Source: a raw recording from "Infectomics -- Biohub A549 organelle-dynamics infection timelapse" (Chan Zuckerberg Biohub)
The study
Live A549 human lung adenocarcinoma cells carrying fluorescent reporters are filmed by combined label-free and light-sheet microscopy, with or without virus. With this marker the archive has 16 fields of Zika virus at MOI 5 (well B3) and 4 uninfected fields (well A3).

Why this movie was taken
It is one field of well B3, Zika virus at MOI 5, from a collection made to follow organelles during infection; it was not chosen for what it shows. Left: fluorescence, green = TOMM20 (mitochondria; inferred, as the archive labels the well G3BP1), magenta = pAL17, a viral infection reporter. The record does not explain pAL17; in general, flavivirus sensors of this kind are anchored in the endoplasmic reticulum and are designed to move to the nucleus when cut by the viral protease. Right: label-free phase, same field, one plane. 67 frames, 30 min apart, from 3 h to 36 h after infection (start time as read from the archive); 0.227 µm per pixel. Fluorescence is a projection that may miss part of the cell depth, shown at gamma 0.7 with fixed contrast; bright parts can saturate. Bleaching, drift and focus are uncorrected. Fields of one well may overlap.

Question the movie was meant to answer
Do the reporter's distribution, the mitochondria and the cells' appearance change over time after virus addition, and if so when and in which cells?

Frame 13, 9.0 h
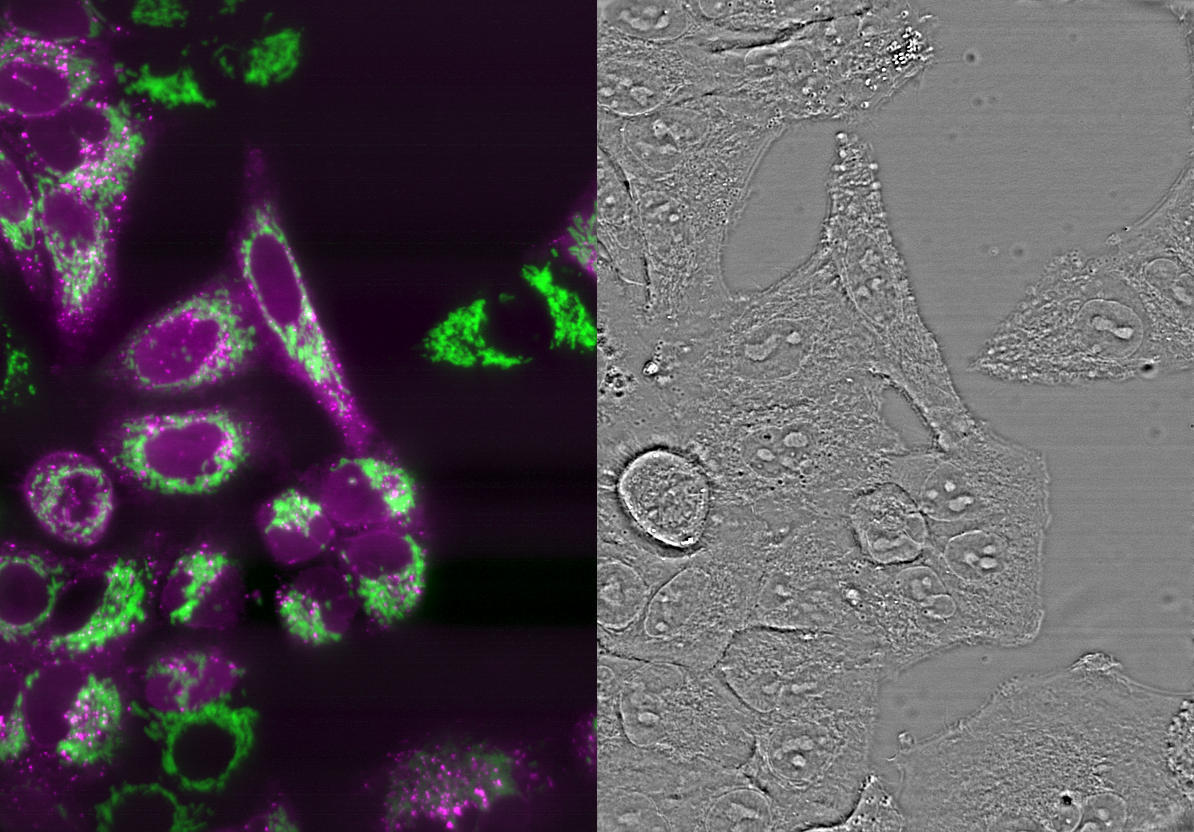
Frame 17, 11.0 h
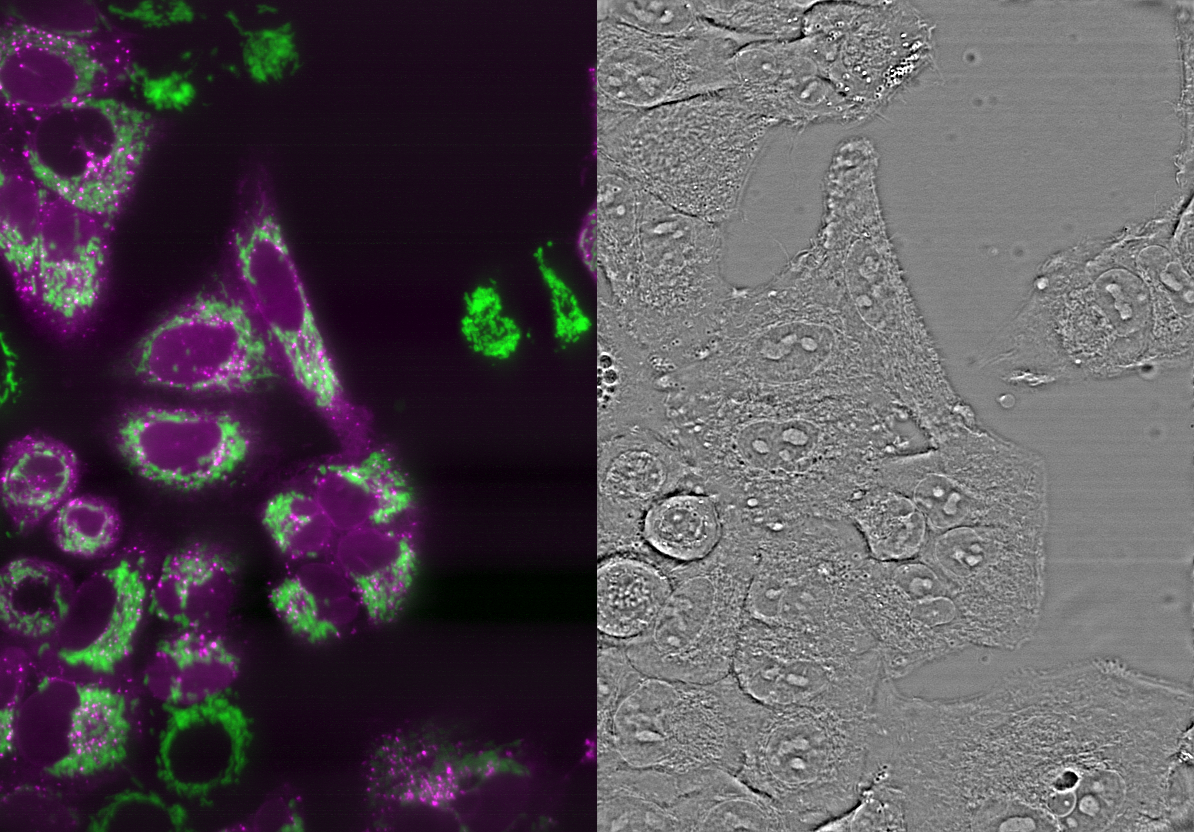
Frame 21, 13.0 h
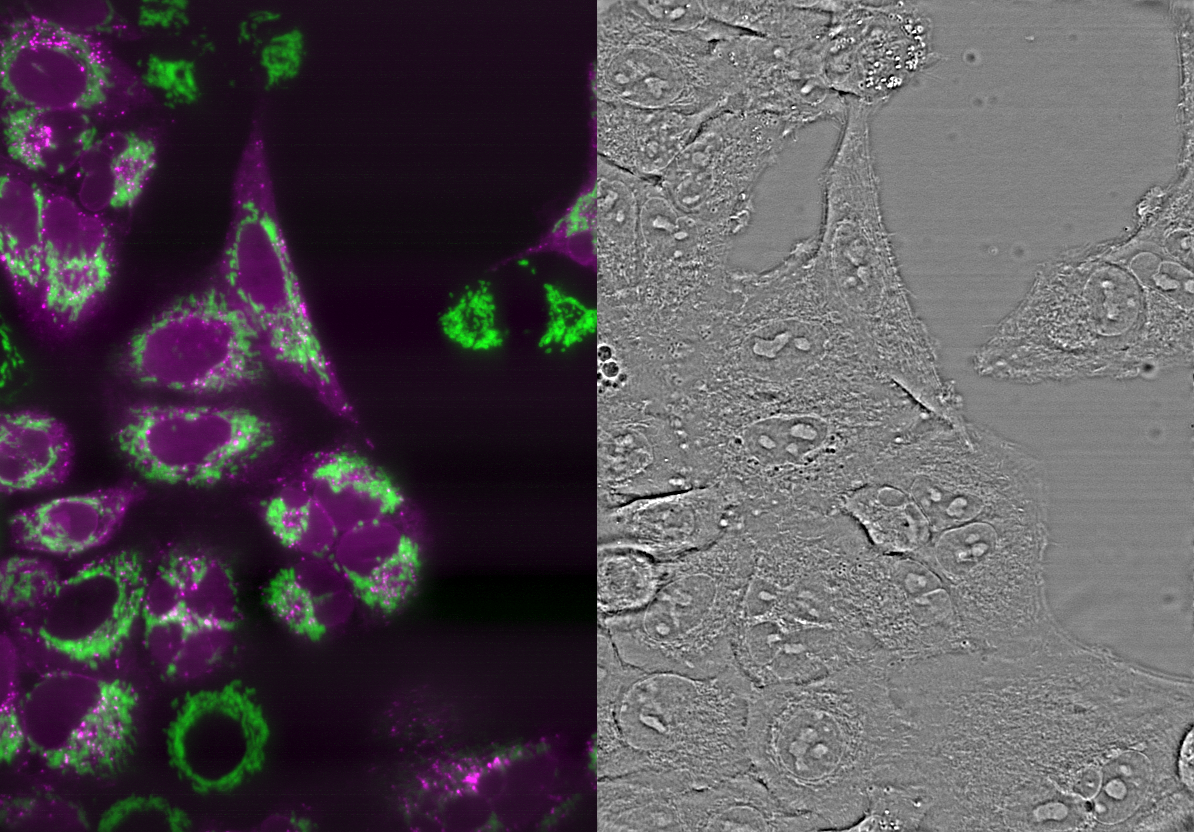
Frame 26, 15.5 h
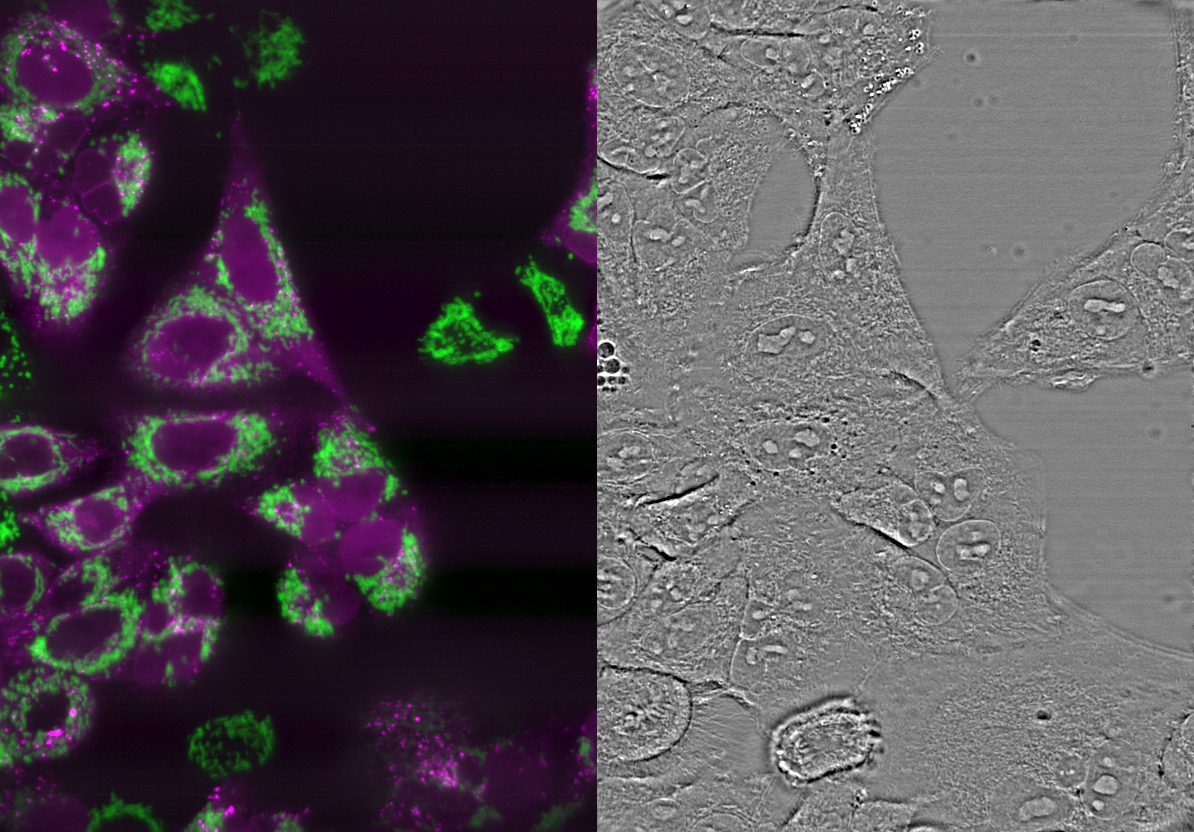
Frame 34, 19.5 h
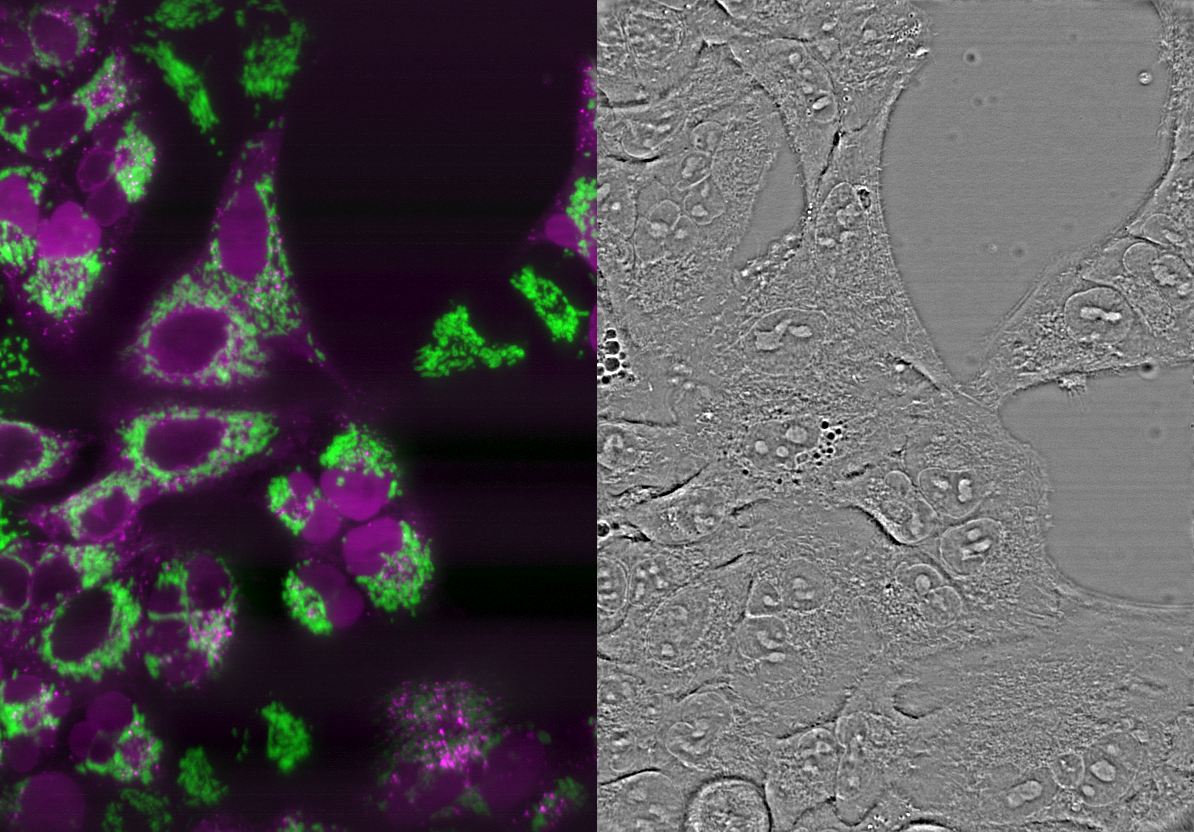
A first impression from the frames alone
Sister cells seem to share the same reporter fate, while unrelated neighbours differ. In the frames, the upper-left sisters brighten together, the two 4.5 h daughters both rise to similar intermediate nuclear levels, and the two 10 h daughters (one spindle-shaped, one at the left edge) both still have dim nuclei late in the movie. Onset between families differs by hours. The inference is that whatever sets the switch time is fixed before or at division and inherited, for example virus load, reporter level or innate state. That would weaken explanations based on local exposure or random late steps. The sample is only about three pairs, and sisters also share their location.

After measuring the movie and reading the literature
Zika-exposed sister cells often switch on together
In 6 of 9 pairs of daughter cells in which both developed the infection signal after Zika virus was added, the signal reached half its rise within an hour of each other, but some close neighbours matched as well and some sisters differed, so inheritance is not shown.

The tests this claim most needs were not run: blind tracking of all divisions, non-sisters matched for both birth time and distance, a second well, and a measure of virus in each cell. One that was run, restricting to early-born families, weakened it. Inheritance is therefore not shown.

In Zika-exposed lung cells the reporter gathers in the nucleus; two uninfected fields show no such late switching. The first reader proposed that sisters share the switch time. The divisions named are real. The upper-left sisters brighten together. The 4.5 h daughters rise together but one ends 1.85 times brighter, partly through an illumination stripe. One 10 h daughter leaves the picture by 22-27 h, so that pair cannot be judged to the end.

I timed nine families in four infected fields of one well, all with an observed division and both daughters switching. In 6 of 9, half-rise times agreed within 1 h (5 of 8 without a nearly flat pair). The mean sister difference was 1.3 h, against 5.7 h for unrelated cells of the same field (permutation p = 0.001-0.003).

Much speaks against going further. At 75% of the rise the similarity is not significant (p = 0.14-0.17), and final brightness is not matched (p = 0.34). Among six early-born families p is 0.08-0.20. Close unrelated cells differ by a median 2.5 h at the same distance, but this leans on one contrast between families also born ~4.5 h apart, and two unrelated neighbour sets match within 0.5-1.5 h. One sister pair differs by 5-6 h by eye.

Could the data form or excerpting produce it? Partly. The projection may omit depth and overlays neighbouring cytoplasm on nuclei, which spoiled pair E's early trace; stripes alter levels; bleaching is uncorrected. Sisters' traces share start and end times, which forces some likeness. Timing only pairs in which both switched hides on/off discordance. None of these makes the nuclear switching itself, which is visible by eye and absent late in uninfected fields.

Seen: close half-rise times in most timed pairs. Untested: the cause. Shared birth time, place, reporter amount and cell state are enough to account for it; inherited virus load or innate state remains possible (about 20%). Sister-matched fates are established for drug-treated cells (PMC6299096), and per-cell half-maximum timing for a dengue reporter (PMC9640912). What may be new is only this small Zika case; my literature search covered open papers only.

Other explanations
1) Inherited virus load or innate state as the main cause, ~20%. For: half-rise likeness survives a linear birth-time adjustment (p = 0.001). Against: pair E, early-born test, no match at 75% or in final level; that adjustment does not remove the shared trace window. 2) Shared birth time/mitotic reset plus shared trace window alone, ~12%. For: family half-rise v birth time Spearman 0.60, p = 0.08, n = 9; traces of families 5 and 6 start at 14 h or later and F ends at 28.5 h for both sisters, so half-rise cannot fall outside. Against: early-born families still range from about 18 to 25 h. 3) Place or local exposure alone, ~8%. For: 1/2 and C/N1 synchronous. Against: 4 v 5; N2 v N3 differ by 5 h at 21 um. 4) Reporter amount, region placement and pair selection alone, ~10%. For: unblinded regions, only both-switching pairs timed, starting brightness differs between lineages. Against: self-normalised rise used; upper-left pairs are visible by eye.

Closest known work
Nearest in logic, opened: PMC6299096: sister fates and death times under cisplatin correlate (rho ~0.64, 93 pairs) whether division came before or after drug, and distance-matched unrelated cells are less alike. Same logic, far stronger controls; drug-treated colon cancer cells, no virus. Nearest in method, opened: PMC9640912: FlavER, an ER-anchored flavivirus protease reporter moving to the nucleus from ~8 h after dengue infection, half-maximum times for 23 cells; dengue in U2OS, and the word 'sister' was not found. Left as possibly new: only the small sister comparison of half-rise times in Zika-exposed A549. Title or opening only, not opened: PMC6418128 (sister transcription, mouse ES cells), PMC6039982 (pedigree correlations, toxin-treated A549), PMC5826272 (variation of dengue/Zika RNA between cells), PMC13307960 (heritable innate-immune gene states).

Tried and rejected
Phase-texture mitosis detection: too many false hits in dense fields; divisions taken by eye. Fixed nuclear threshold of 200: rejected, starting brightness differs. 25% rise for pair E (11.5/11.0 h): artefact of overlying bright cytoplasm, replaced by eye; the first, uncorrected 25% test gave 1.28 v 5.1 h, p = 0.0002 pooled and 0.01 within field and is not relied on; corrected and without B it gives 2.0 v 4.3 h expected, p = 0.01. The 50% test without B: 1.38 v 4.38 h expected, p = 0.003. D1/D2 in 002002 (lacking the mitochondrial marker; one switches, one does not) may be related, but no division was seen: not counted, though it points against inheritance if they are sisters. 2a/2b rise together, no division seen: neighbours only. Divisions with both daughters dark in 002002 and other divisions in 002003 were not timed. Flat bright area also falls from its start value in infected fields (1.1-2.0% to 0.5-1.1%), with a dip (0.09-0.47%) and partial recovery; uninfected fields fall to 0.07-0.15%.

